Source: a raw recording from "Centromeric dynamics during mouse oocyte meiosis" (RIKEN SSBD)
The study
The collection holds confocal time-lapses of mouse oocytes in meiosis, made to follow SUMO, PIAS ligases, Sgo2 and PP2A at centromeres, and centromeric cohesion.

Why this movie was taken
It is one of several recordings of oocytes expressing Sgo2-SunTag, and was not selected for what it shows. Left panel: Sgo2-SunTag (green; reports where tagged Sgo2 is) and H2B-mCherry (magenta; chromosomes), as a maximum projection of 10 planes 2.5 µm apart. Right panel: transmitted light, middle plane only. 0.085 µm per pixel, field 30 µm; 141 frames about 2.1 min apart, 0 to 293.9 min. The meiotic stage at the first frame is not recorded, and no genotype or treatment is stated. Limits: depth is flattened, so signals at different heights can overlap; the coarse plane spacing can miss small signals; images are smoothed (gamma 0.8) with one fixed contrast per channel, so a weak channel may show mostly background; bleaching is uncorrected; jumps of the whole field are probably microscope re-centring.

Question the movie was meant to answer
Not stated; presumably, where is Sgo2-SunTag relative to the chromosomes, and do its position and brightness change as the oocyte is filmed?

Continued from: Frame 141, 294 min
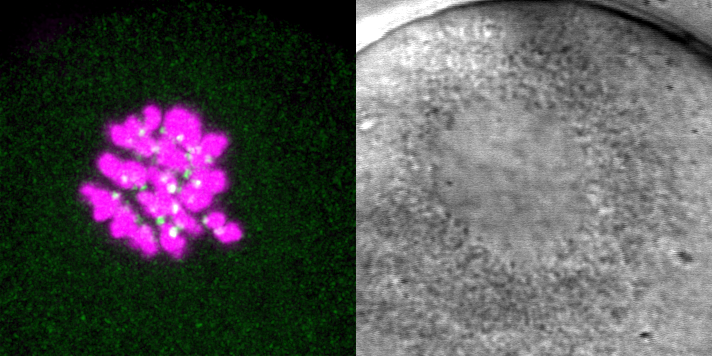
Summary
A mouse oocyte divides twice without an intervening S phase. Arm cohesion must fail first, while pericentromeric cohesion, which in other work is protected by Sgo2–PP2A, holds sisters together until meiosis II. This oocyte began with about 20 probable bivalents, several with Sgo2-SunTag at opposite tips. They jostled in place until about 80 min, then many came to lie along one axis by 99–120 min. Either they became bi-oriented late, or a plate first seen near end-on was turning into view; no edge-on plate was ever seen. At 120–124 min the homologues came apart with Sgo2-SunTag still on their centromeres, and by 128 min they formed two sets. The foci almost vanished between 124 and 128 min. The sets moved apart, and a furrow closed around the polar body in the imaged plane by 143 min. The retained dyads stayed condensed, with no visible nucleus. Sgo2-SunTag reappeared from about 204–210 min, as the packed dyads began to spread. They then formed a rosette in prometaphase II, or possibly a face-on plate, and had not entered anaphase II by 294 min.

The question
The movie answers this partly, and clearly for the overall pattern. Sgo2-SunTag sits at chromosome tips in meiosis I (0 and 61 min), where mouse centromeres are expected. Its foci are still as many and as bright at 124 min, when homologues have separated, and are almost absent by 128 min, including at 136 min. They return on retained dyads from about 204–210 min, are bright by 244 min and persist at 294 min. Loss within minutes, while the diffuse signal was at first unchanged, followed by recovery cannot be explained by bleaching. A sibling oocyte loses its foci at anaphase I in the same way, and endogenous Sgo2 is also displaced at meiosis I exit and recruited again for metaphase II (PMC12436617). The movie cannot separate release from degradation, exclude small residual pools, or place Sgo2 relative to kinetochores, because centromeres are unlabelled and planes are widely spaced. Shorter flicker probably reflects depth and tilt. Protection of cohesion is not tested.

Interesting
1. Centromeric Sgo2 outlasted arm cohesion by only minutes: foci were intact as homologues split (122–124 min) and nearly gone four minutes later. The protector may need to be present only while separase first acts. I am sure of the order, since a focal shift would also have dimmed the diffuse signal at 126 min, but not that separase had finished by then. A separase sensor with labelled Rec8, at faster sampling, would test this.

2. The retained dyads showed clear Sgo2 foci by 210 min, when the packed mass was only starting to open (223 min). Reloading may therefore precede, or accompany, kinetochore capture by the new spindle. I am moderately sure of the order, since packing and depth could hide earlier foci. Finer planes, labelled microtubules, and Cdk1 or Bub1 inhibition would test it.

3. The presumed polar-body chromosomes stayed condensed and carried only a few faint Sgo2 foci while the oocyte's dyads had many bright ones (244–248 min). Polar-body cytoplasm may have less reporter or less loading activity. I am unsure which: its diffuse signal was several times lower and the set only partly imaged. Whole-volume imaging, with staining for endogenous Sgo2 and phosphorylated H2A, would help distinguish these.

4. Before anaphase the bivalents spread about 16 µm along their shared axis. Poor alignment is possible, and the checkpoint of mouse oocytes responds weakly to a few misaligned bivalents (PMC3898714), but a plate viewed obliquely would look the same, as a sibling oocyte does when it rolls. Imaging in depth would decide.

